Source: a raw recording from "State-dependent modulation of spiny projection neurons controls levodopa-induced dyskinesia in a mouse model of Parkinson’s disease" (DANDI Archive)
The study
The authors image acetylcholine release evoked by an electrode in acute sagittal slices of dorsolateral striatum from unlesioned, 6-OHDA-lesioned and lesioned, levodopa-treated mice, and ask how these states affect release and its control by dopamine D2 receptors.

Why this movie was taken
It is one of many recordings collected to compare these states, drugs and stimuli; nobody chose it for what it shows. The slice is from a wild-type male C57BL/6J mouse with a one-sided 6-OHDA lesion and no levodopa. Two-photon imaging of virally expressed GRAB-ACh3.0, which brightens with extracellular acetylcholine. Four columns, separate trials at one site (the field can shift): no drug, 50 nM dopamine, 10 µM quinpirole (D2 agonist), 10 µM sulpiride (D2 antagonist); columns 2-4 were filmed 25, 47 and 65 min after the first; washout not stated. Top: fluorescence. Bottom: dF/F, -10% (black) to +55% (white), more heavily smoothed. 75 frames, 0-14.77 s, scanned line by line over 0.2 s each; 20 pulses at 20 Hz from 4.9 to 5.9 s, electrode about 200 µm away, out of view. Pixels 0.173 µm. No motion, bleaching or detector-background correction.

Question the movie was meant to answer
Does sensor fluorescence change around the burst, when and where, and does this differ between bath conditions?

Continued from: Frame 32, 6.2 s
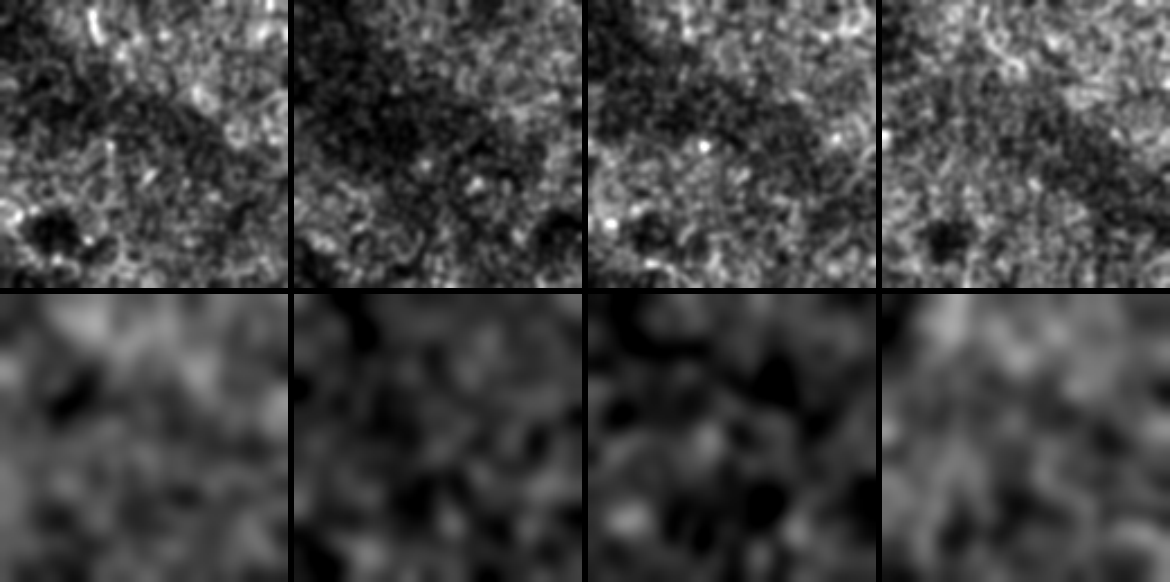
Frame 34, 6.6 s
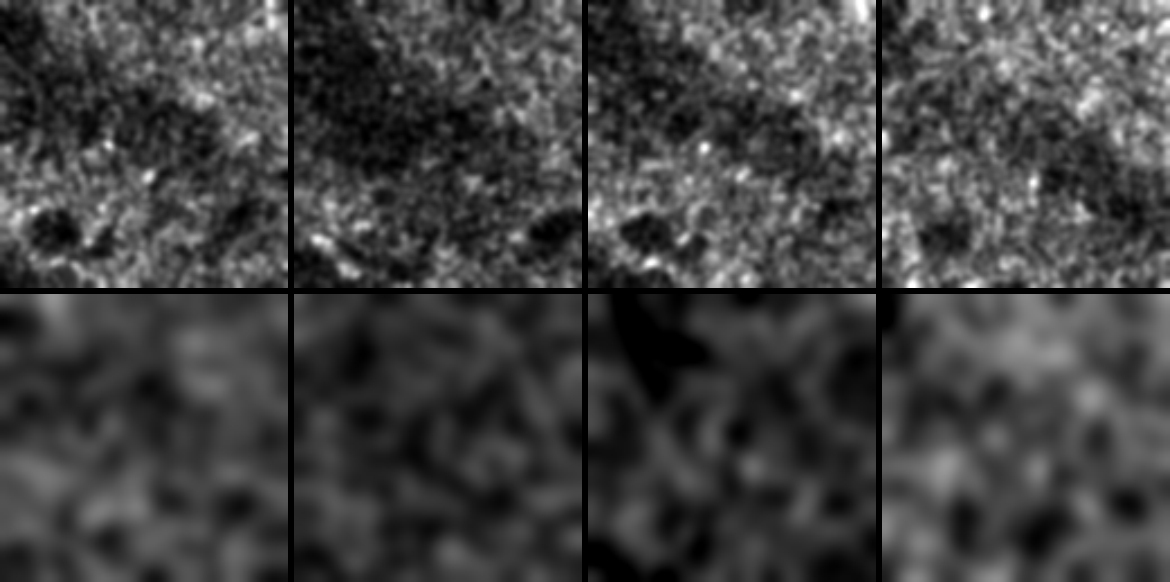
Extracellular acetylcholine is clearing from the striatal neuropil about 0.7 s after the train. Without drug, GRAB-ACh3.0 has dimmed clearly over 0.4 s, especially above the band, from about 9% to 6%, consistent with acetylcholinesterase removing transmitter and the sensor unbinding.

The sulpiride trial has instead held near 10-11% since 6.0 s and is now the brighter of the two, so the two trials clear differently. D2 block should not slow the enzyme itself. Cholinergic interneurons might keep firing after the burst if a residual D2-dependent pause is blocked, but with little dopamine expected after a lesion, a different field or drifting baseline is just as plausible.

Neuropil beside the dark hole without drug still ranks among the brighter areas, which leaves the case for denser release sites there open.

Dopamine and quinpirole stay near rest. Quinpirole's dark patch lies in the sensor-poor band, where it has been present in most scans since 5.6 s, and the tissue remains displaced by about 0.3 µm, so it is unlikely to be a real acetylcholine dip.

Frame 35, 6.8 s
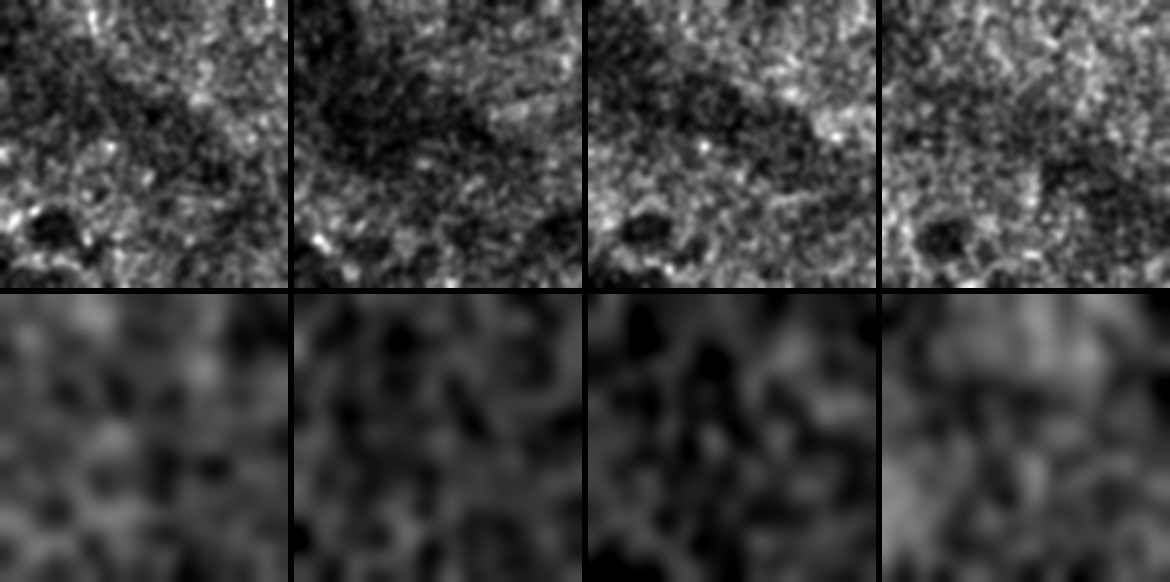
Acetylcholine continues to clear slowly, about 0.9 s after the train. In sulpiride, GRAB-ACh3.0 has dimmed across the band and much of the centre, while the neuropil above the band and at the margin beside the dark hole stays raised. Without drug the signal is little changed, still modestly above rest and patchy. The tail is now shallow compared with the rise, probably because acetylcholinesterase has removed most of the transmitter and the sensor is unbinding, with perhaps some residual release.

Sulpiride still looks somewhat brighter above the band, but its partial fall leaves my 6.6 s suggestion of firing sustained by D2 block without firm support. Its new dark patch at the far edge is probably noise or a small shift, because acetylcholine clearance should not take a local signal below rest so abruptly.

Dopamine and quinpirole remain near rest. Quinpirole's large dark patch has broken into smaller ones, but that part of the band is still slightly below rest, so a lasting offset from tissue displacement or drift fits better than flicker, and better than an acetylcholine dip in tissue with so little sensor. Its small spots above the band are within earlier flicker.

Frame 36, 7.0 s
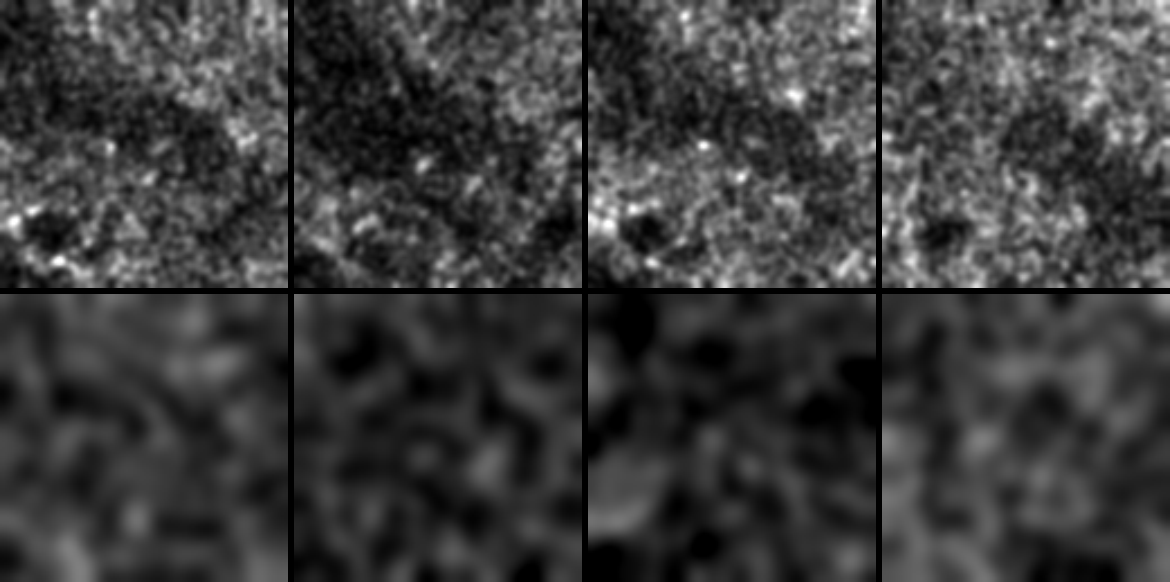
Acetylcholine is nearing its resting level about 1.1 s after the train. In sulpiride, GRAB-ACh3.0 has dimmed most above the band, where the signal was still clearly raised one scan ago, and the trial now sits only slightly above the no-drug one, which has itself dimmed a little. The extra tail in sulpiride was therefore brief, which further weakens my 6.6 s idea of firing sustained by D2 block. Both trials fit acetylcholinesterase having removed most transmitter, with slow sensor unbinding leaving a small residue. Sulpiride's dark edge patch has gone, confirming that it was not an acetylcholine dip.

In quinpirole, the neuropil beside the dark hole brightens in both raw fluorescence and dF/F, at a place that responded strongly without drug. A spontaneous local release is possible, but this membrane-rich rim would also brighten with a slight focus shift, and one scan cannot decide. The rest of that field, and the dopamine trial, remain near rest, so there is no general delayed release.

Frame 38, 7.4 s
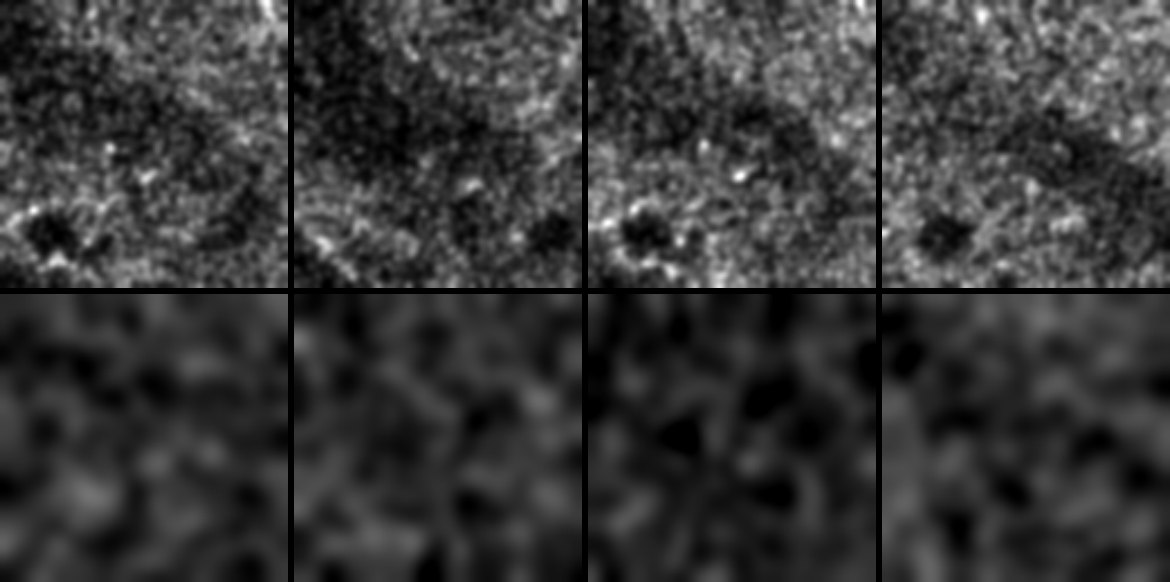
Extracellular acetylcholine has returned close to its resting level about 1.5 s after the train, in keeping with acetylcholinesterase having cleared the evoked transmitter and most sensor having unbound. In sulpiride, GRAB-ACh3.0 stayed patchily raised, including beside the dark hole, for one more scan before dimming to nearly the no-drug level. The extra tail therefore lasted slightly longer than I judged at 7.0 s. Slower clearance, residual firing under D2 block or baseline drift could each explain it, and one trial cannot choose.

In quinpirole, the bright neuropil beside the dark hole faded over two scans. Because the tissue is still displaced by about 0.3 µm, movement of the membrane-rich rim or flicker is likelier than a sustained local release. That field now sits about 2% below rest overall, whereas dopamine stays near it. A pause in tonic release is possible, but uncorrected bleaching or drift could look the same. No trial shows a delayed second wave of release.

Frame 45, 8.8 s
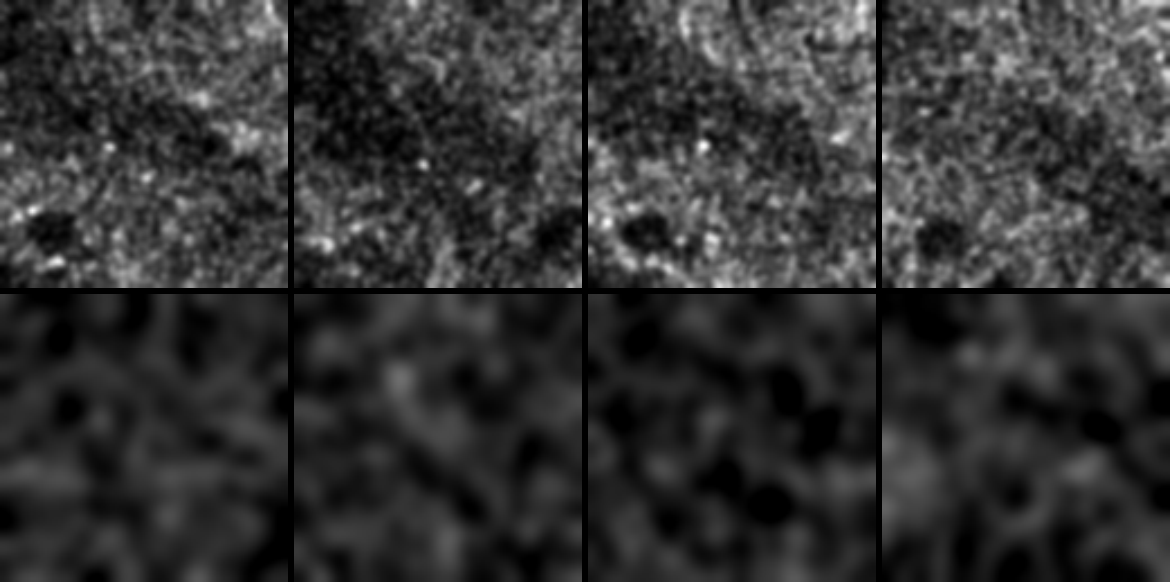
The striatal neuropil has settled back to rest, with extracellular acetylcholine showing no visible second rise up to 2.9 s after the train. Without drug, the last faint GRAB-ACh3.0 residue fades into flicker by about 7.8 s, and sulpiride loses its small excess by about 8.0 s. Release and acetylcholinesterase are therefore probably back in balance. Sulpiride's patch near the dark hole at 8.8 s is within the local flicker and follows quieter scans, so it gives little support for renewed firing under D2 block.

Quinpirole sits about 2% below rest, with its darkest patches mostly in the sensor-poor band, where noise weighs most. Because this lasts without recovery, its signal was already drifting down before the burst, and D2 activation left little evoked release, bleaching or slow drift now seems likelier than the pause in tonic release I raised at 7.4 s. Dopamine stays near rest, its brighter spot above the band within earlier flicker. D2 activation thus reduced the burst without producing a late release.

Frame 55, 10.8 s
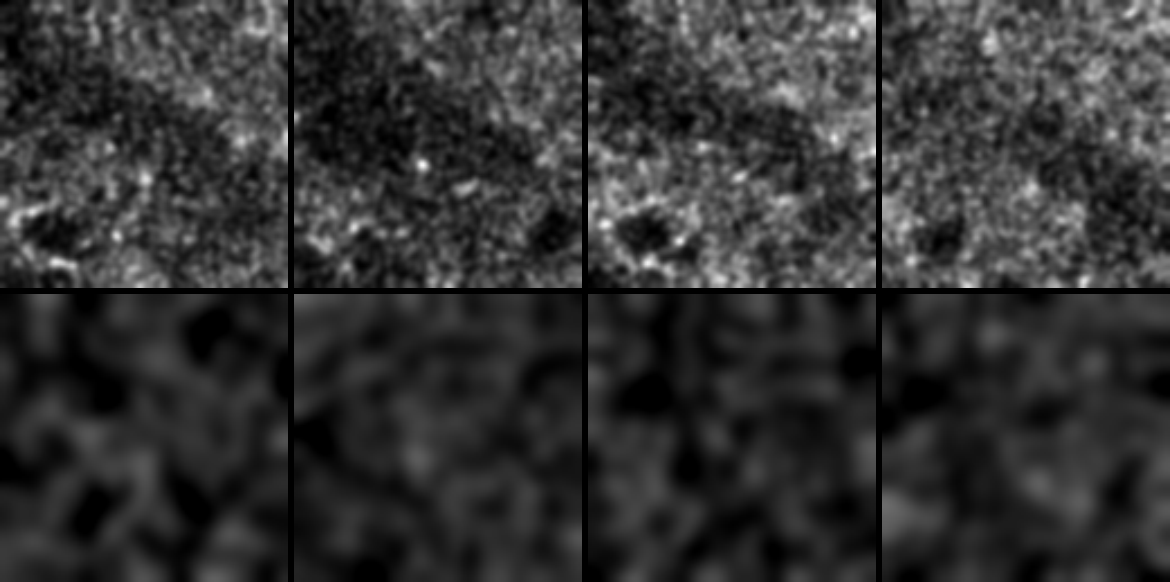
The striatal neuropil stays at rest up to about 4.9 s after the train, with no second wave of acetylcholine in any trial. Tonic release and acetylcholinesterase are probably balanced, and the cholinergic axons show no large synchronised rebound, though one confined to a few axons could be lost in the flicker.

Without drug, GRAB-ACh3.0 brightens above the band at 9.2 s, but the patch loses its shape by the next scan shown and is gone by 9.8 s. A brief local release cannot be excluded, but nothing spreads or recurs there, so noise is likelier. Sulpiride's patch near the dark hole is gone at 9.2 s and a weak one returns at 10.8 s, which still gives no support for sustained firing under D2 block.

Quinpirole's low patches move from scan to scan, and by 10.8 s the no-drug trial has similar ones, but its field average stays 2-3% below rest in most scans while the other trials lie within about 1-2%. The offset is small yet steady, so it is not just flicker. Slow drift or bleaching, with a residual tissue displacement of about 0.2 µm, explains it better than a pause in tonic release lasting several seconds.

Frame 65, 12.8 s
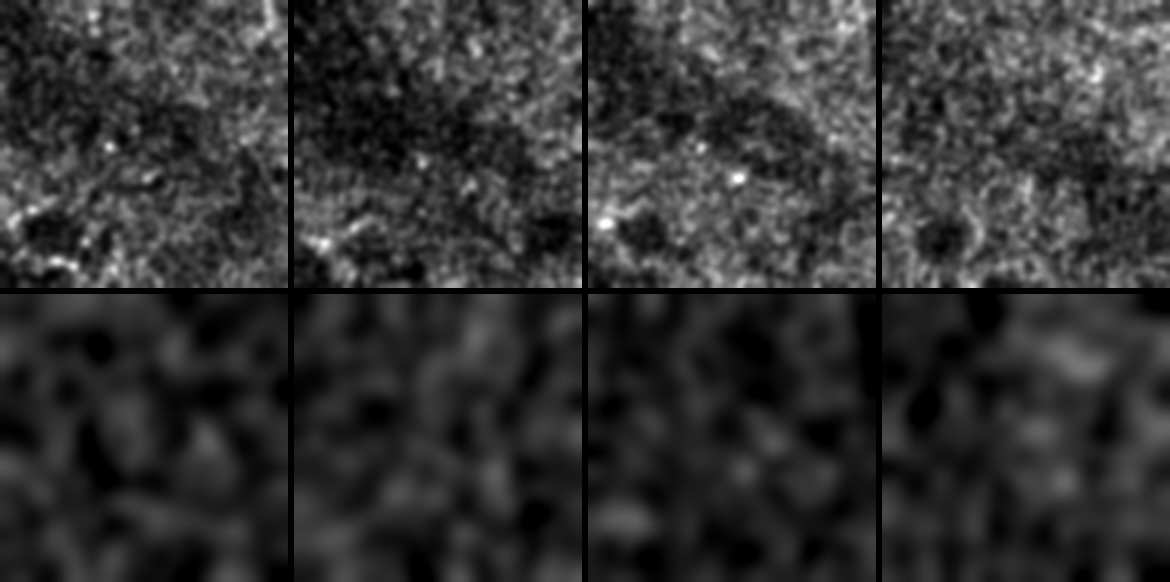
The striatal neuropil remains at rest up to 6.9 s after the train, with no field-wide return of acetylcholine in any trial. Tonic release and acetylcholinesterase are therefore probably still balanced, as before the burst.

The one feature worth following is in sulpiride, where GRAB-ACh3.0 brightens above the band at 11.8 s, weakens, and rises again in nearly the same place at 12.8 s. Repeated local release from a few cholinergic axons is possible, but the patch does not spread, and at 12.8 s the opposite side of the field is darker, so uncorrected tissue movement or noise could explain it. It does not establish renewed firing under D2 block, and the earlier patch near the dark hole does not persist.

In quinpirole, two points, one beside the dark hole, brighten briefly with small dF/F peaks. They lie on spots bright before, so fixed sensor-rich membrane moving slightly in focus is likelier than release escaping D2 restraint. Dopamine stays within flicker.

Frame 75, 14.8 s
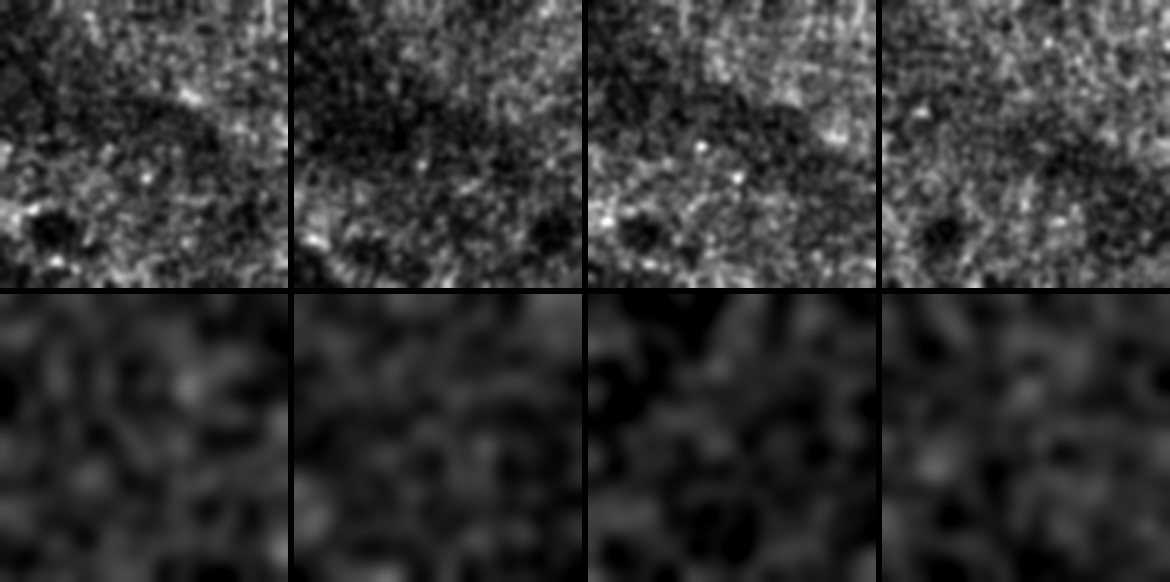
The striatal neuropil ends the recording at rest, with no field-wide return of acetylcholine up to 8.9 s after the train. Tonic release and acetylcholinesterase probably remain balanced in all four trials.

In sulpiride, GRAB-ACh3.0 brightening above the band vanishes by 13.2 s, returns broadly at 13.8 s, is gone at 14.2 s and reappears weakly at 14.4 s. This recurrence keeps intermittent local release possible, but its shape and position shift and dark patches appear beside it, so tissue movement or noise remains plausible. Without drug, a point on the band's upper border brightens at 13.2-13.4 s and again at 14.8 s, more like fixed sensor-rich membrane. Quinpirole's lowest signal again lies largely in the sensor-poor band.

Overall, the burst evoked fast acetylcholine release that sagged during stimulation and cleared over 1-2 s. Dopamine and quinpirole strongly reduced it, so D2 restraint probably survives the lesion if this is the lesioned side; sulpiride revealed no D2 tone. Single ordered trials cannot establish supersensitivity.

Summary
Cholinergic axons in dorsolateral striatum release acetylcholine, which membrane GRAB-ACh3.0 reports; acetylcholinesterase is known to clear it quickly. From 0 to 4.8 s the neuropil was at rest in all four trials, with no field-wide release. By 5.0 s, within about one scan of the first pulse, the axons had released a large burst without drug (about 35% in tissue scanned after onset) and a slightly weaker one in sulpiride (30%). With D2 receptors activated, the response was smaller and built up later, reaching about 12% in dopamine and 8% in quinpirole by 5.2 s, as expected if D2 receptors on the axons reduce vesicle release, most of all on the first pulses. From 5.2 to 5.8 s the two large responses sagged to about 17% despite continued pulses, so release per pulse was probably falling. When the train ended at about 5.9 s the signal dropped by two fifths within one scan, then more slowly, while sulpiride held near 10% until 6.6 s. Both were near rest by about 7.4 s and at rest by about 8.0 s. Enzyme clearance, sensor unbinding and perhaps residual release set this tail. No synchronised second release followed up to 14.8 s; late local patches were not separable from noise or movement.

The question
Largely answered for timing, partly for drugs. Fluorescence clearly rises around the burst: it is absent at 4.8 s, present at 5.0-5.2 s, still raised at 6.0 s and nearly gone by 7.4 s. It rises across most neuropil, strongest beside the dark hole and above the sensor-poor band. The conditions differ clearly at 5.0-5.2 s: no drug is strongest, sulpiride somewhat weaker, dopamine reaches about 40% of the no-drug field average at 5.2 s and quinpirole about 30%. Quinpirole is the firmest comparison because its field closely matches no drug; dopamine's is shifted by about 2 µm. The large sulpiride response argues against simple rundown, but single ordered trials and unstated washout prevent firm effect sizes. The pulses also displaced the tissue by about 0.3-0.6 µm, which affects small dF/F patches but barely changes the field averages. At two unlesioned sites of the same dataset, quinpirole left more than half of the peak and the no-drug response collapsed during the train unless sulpiride was present. This fits a loss of the dopamine brake here, and perhaps stronger D2 restraint, but different animals cannot prove either.

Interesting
First, acetylcholine peaks early and sags during the train, equally without drug and in sulpiride. I am sure of the sag, less of its cause. Sulpiride's failure to prevent it suggests a D2-independent process here, such as vesicle depletion or muscarinic autoreceptors; sensor desensitisation is also possible. Single pulses against trains, with a muscarinic antagonist, and steady applied acetylcholine would help separate these.

Second, neuropil beside the dark hole responds most strongly without drug and in sulpiride, filmed 65 minutes apart, and weakly but above its surroundings in quinpirole. It survives correction for tissue movement, so I am fairly sure it is repeatable, but unsure whether it marks dense release sites or better local sensor signal. Repeated trials, saturating acetylcholine to map sensor range, and later staining for cholinergic terminals would test it.

Third, D2 activation changes the shape as well as the size of the response. Without drug the first pulse supplies most of the rise; in quinpirole, and less clearly in dopamine, the signal builds over several pulses, as it does in quinpirole at the unlesioned sites. Lower release probability that spares vesicles for later pulses could explain this. Also, 50 nM dopamine suppresses strongly, though less than 10 µM quinpirole. Faster line scans with paired pulses, and dose-response curves at a fixed site in lesioned and unlesioned slices, with sulpiride added to dopamine, would test both.

